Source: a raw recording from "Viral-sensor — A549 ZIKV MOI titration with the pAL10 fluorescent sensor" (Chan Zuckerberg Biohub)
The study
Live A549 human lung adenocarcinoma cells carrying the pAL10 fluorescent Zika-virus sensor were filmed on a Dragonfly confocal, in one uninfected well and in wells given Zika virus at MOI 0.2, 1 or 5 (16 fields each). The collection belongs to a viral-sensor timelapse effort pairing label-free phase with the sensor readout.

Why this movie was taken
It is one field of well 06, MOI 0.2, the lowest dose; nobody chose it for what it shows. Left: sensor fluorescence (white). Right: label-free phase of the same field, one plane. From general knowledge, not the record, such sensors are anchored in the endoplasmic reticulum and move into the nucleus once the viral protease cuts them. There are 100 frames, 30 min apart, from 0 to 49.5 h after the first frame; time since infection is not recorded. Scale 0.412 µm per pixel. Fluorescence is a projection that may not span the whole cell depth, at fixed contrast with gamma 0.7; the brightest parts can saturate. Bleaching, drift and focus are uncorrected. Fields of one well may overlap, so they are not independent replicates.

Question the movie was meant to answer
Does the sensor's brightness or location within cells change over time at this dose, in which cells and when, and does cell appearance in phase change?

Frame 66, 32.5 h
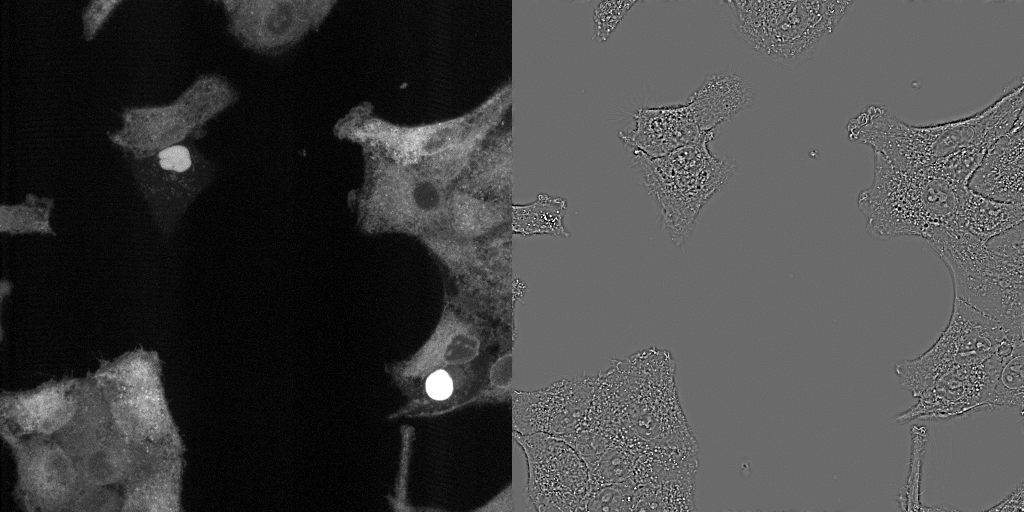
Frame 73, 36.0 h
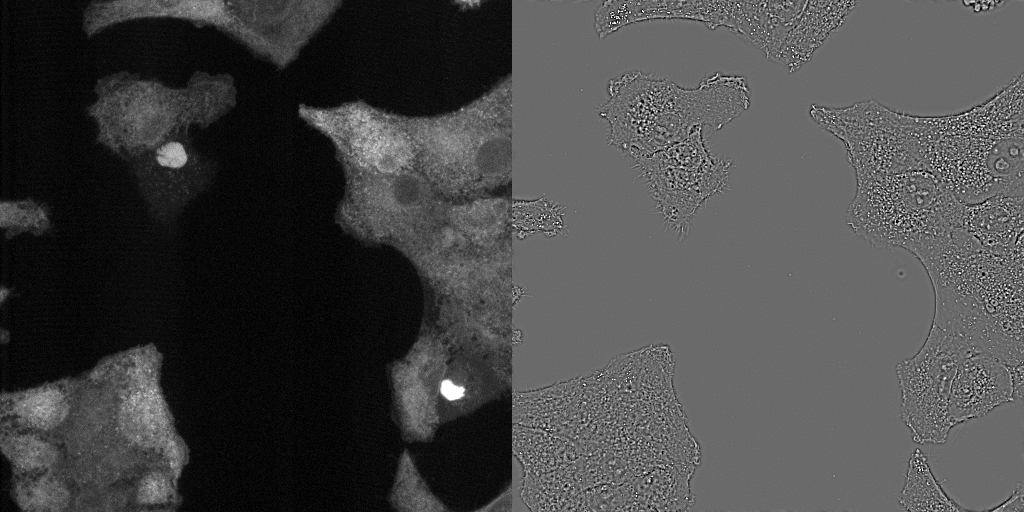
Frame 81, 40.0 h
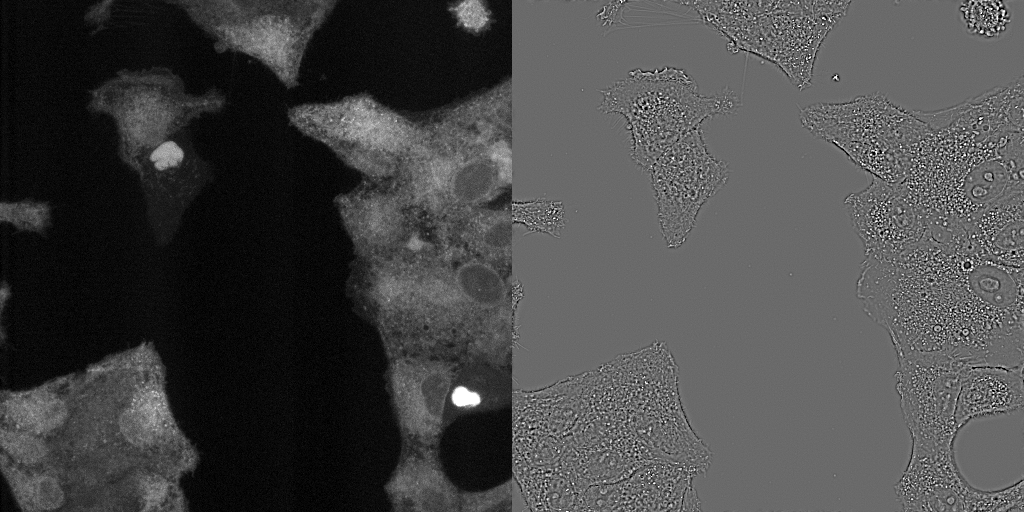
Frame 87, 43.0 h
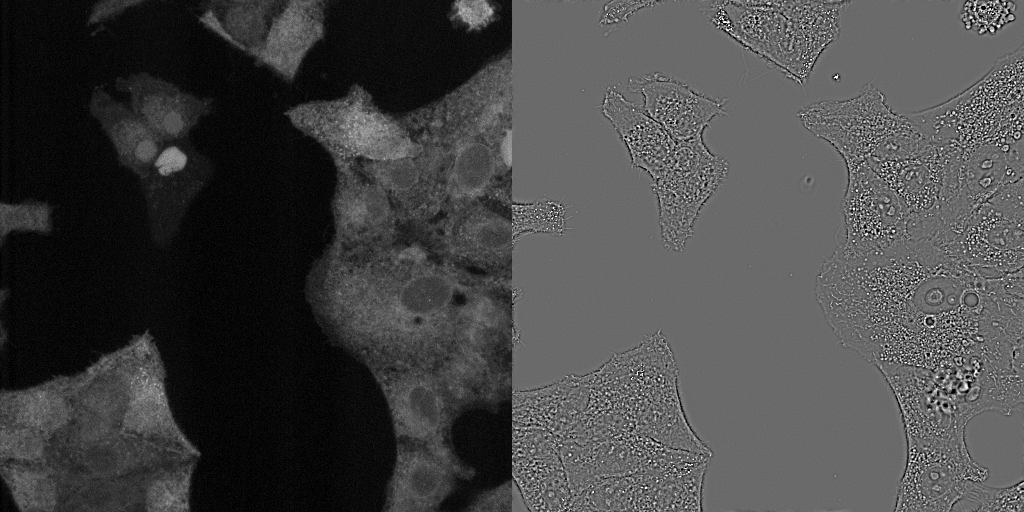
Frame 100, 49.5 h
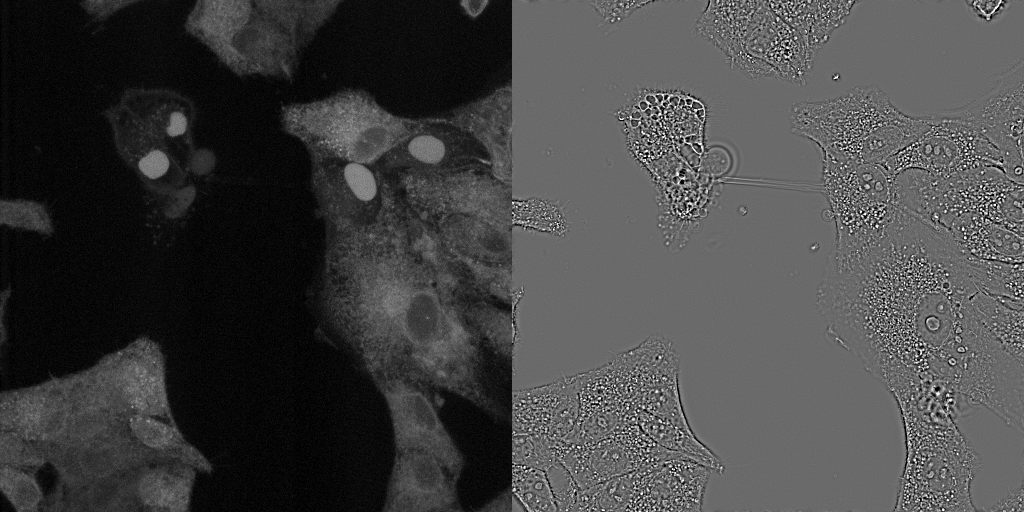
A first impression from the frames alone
Two sister cells switch on the protease signal almost together, about 6 h after their mother divided with a dark nucleus. Seen: the mother's nucleus is clearly dark at 36.5 h. Both daughters have rimmed nuclei no brighter than cytoplasm at 43.5 h, both are brighter by 45 h, and both are strongly nuclear with depleted cytoplasm by 49.5 h. Touching cells keep dark nuclei. Inference: a pre-protease infection, such as replicating genomes or shared ER, may have been split between the daughters, so the sensor clock kept time through mitosis. Joint exposure of adjacent sisters to progeny virus, or equal susceptibility inherited from the mother, would look the same. With one pair the synchrony could be chance.

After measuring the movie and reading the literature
Zika sensor fires in both daughters after division
In one clear case, a lung cell whose Zika sensor still looked uninfected divided, and about six hours later both daughters switched the sensor on within an hour of each other, which may mean that the mother was already infected.

What is missing: there is no viral RNA or NS3 stain, no known infection time, no lag for this sensor, and no test of sisters against distance-matched neighbours. Whether the mother was infected is therefore inferred.

Seen. The observation holds in its 1 pair. On the free edge of the right-hand group a cell with a clearly dark nucleus (N/C 0.40-0.67 up to 36.5 h) rounds at 37.5 h and is two cells at 38.0 h. Both daughters are at 0.90 at 43.5 h. They cross 1.1 at 43.87 and 44.06 h, and end at 3.5-4.0 with emptied cytoplasm. Later thresholds separate them by 0.5-0.9 h. Nothing saturates, and a measured neighbour and the leader cell show no upward trend. In one uninfected division, daughters stay at 0.88-1.09 up to 8 h after division.

A second pair, missed in the first reading, is in the same movie. The isolated left cell divides at 41.5-42 h and both daughters are at 1.6-1.7 by 43.0 h. Her N/C reached 1.34 before rounding, but her nuclear signal rose only slightly and was flat over the last hour, so she is not a clear case of a dark mother or of a converting one. In two other infected movies one fully nuclear cell each divided into two converted daughters. Infected A549 cells can therefore complete mitosis and pass the signal to both daughters; that is not the same as passing on a silent infection.

Inferred. For pair A the best argument is time, not synchrony. In a related A549 reporter the first translocation came 8-9.5 h after infection at MOI 10 (PMC5850402); these daughters had 6-7 h. If the lag is similar, the mother was infected while her nucleus was dark. Against this, that lag is from another construct and imaging set-up. Two neighbours not shown to be sisters began converting 0.3-1 h apart, so joint exposure remains a serious rival. A doublet in the same movie, possibly sisters, converted about a day apart. Projection and focus can shift single values, not make the sustained rise. A clock through mitosis is untested.

Novelty. The record has no such analysis. The reporter papers opened give single-cell timing but, in the passages read, no lineage timing. Spread by cell division is known in kind for hepatitis delta (abstract only). Left as new is one live example for early Zika infection. It needs lineage tracking in all fields and staining of sensor-dark mitotic cells.

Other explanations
1. Joint exposure of adjacent sisters to progeny virus after division: about 24%. For: converted cells lie in the same field; two neighbours in field_0_6_001002, not shown to be sisters and with different sensor brightness, crossed N/C 1.1 at 32.53 and 32.87 h and 1.25 at 32.83 and 33.78 h, gaps of 0.34 and 0.95 h against 0.19 and 0.48 h for pair A. Against: only 6-7 h is available, less than the published lag; a measured neighbour stayed dark.
2. Virus bound or endocytosed by the mother, split at division, uncoated after: about 10%. The delay makes it hard but does not exclude it.
3. Equal inherited susceptibility or sensor level with chance timing: about 5%. One pair cannot exclude it.
4. Mitotic, focus, projection or display artefact: about 1%. Nuclei stayed grey for over 5 h after division, then rose for over 5 h while cytoplasm emptied; no saturation; uninfected daughters stayed at or below 1.09. The projection and focus alternation can shift single N/C values and the onset by a frame or so, but not produce a monotonic rise to 3.5-4.0 in two separate nuclei. The stored frames are every frame of the file, so excerpting is not a cause.

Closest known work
Nearest opened: PMC5850402 (passages read): ZIKV-NLS-GFP in A549, ER-tethered, nuclear on protease cleavage; first translocation 8-9.5 h, nearly complete 10-12.5 h at MOI 10, none in mock. Same cell line and sensor principle. It proposes using the tool to study mitosis; no daughter or sister timing in the passages read. Left as new: one live record of sensor-dark division followed by both daughters converting.
PMC9640912 (passages read): dengue protease reporter with ER marker, single-cell kinetics; no lineage result among the passages returned.
Not opened, abstract openings only: PMC11209313, cell-division-mediated spread of hepatitis delta-like agents, same general idea in another virus; PMC13252043, HCV spread model with cell proliferation; PMC5180086, Zika mitotic abnormalities in neural progenitors; PMC6299096, sister fates similar irrespective of proximity in an uninfected cancer line, the basis for rival 3.

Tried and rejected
An automatic count of bright smooth nuclei gave 0-4 hits per frame in the uninfected movie and up to 8 where few or no cells had converted; it failed its control and is not used.
Two neighbours in field_0_6_001002 were first thought to be sisters. Tracing did not support it: the left cell enters from above near frames 43-44, the right traces to a division near frames 18-19. Kinship is not fully excluded. The right cell's own sister was not followed.
The isolated left doublet converted one cell near 17-18 h and the partner's lineage near 41-43 h. Their division was not seen, so they are not counted as discordant sisters; if they are sisters, they speak against general synchrony.
Conversion without a recent division also occurs (field_0_6_001002, cell converting near frame 72, no division seen from frame 50).
No sister-versus-neighbour statistics: too few pairs, and fields may overlap.

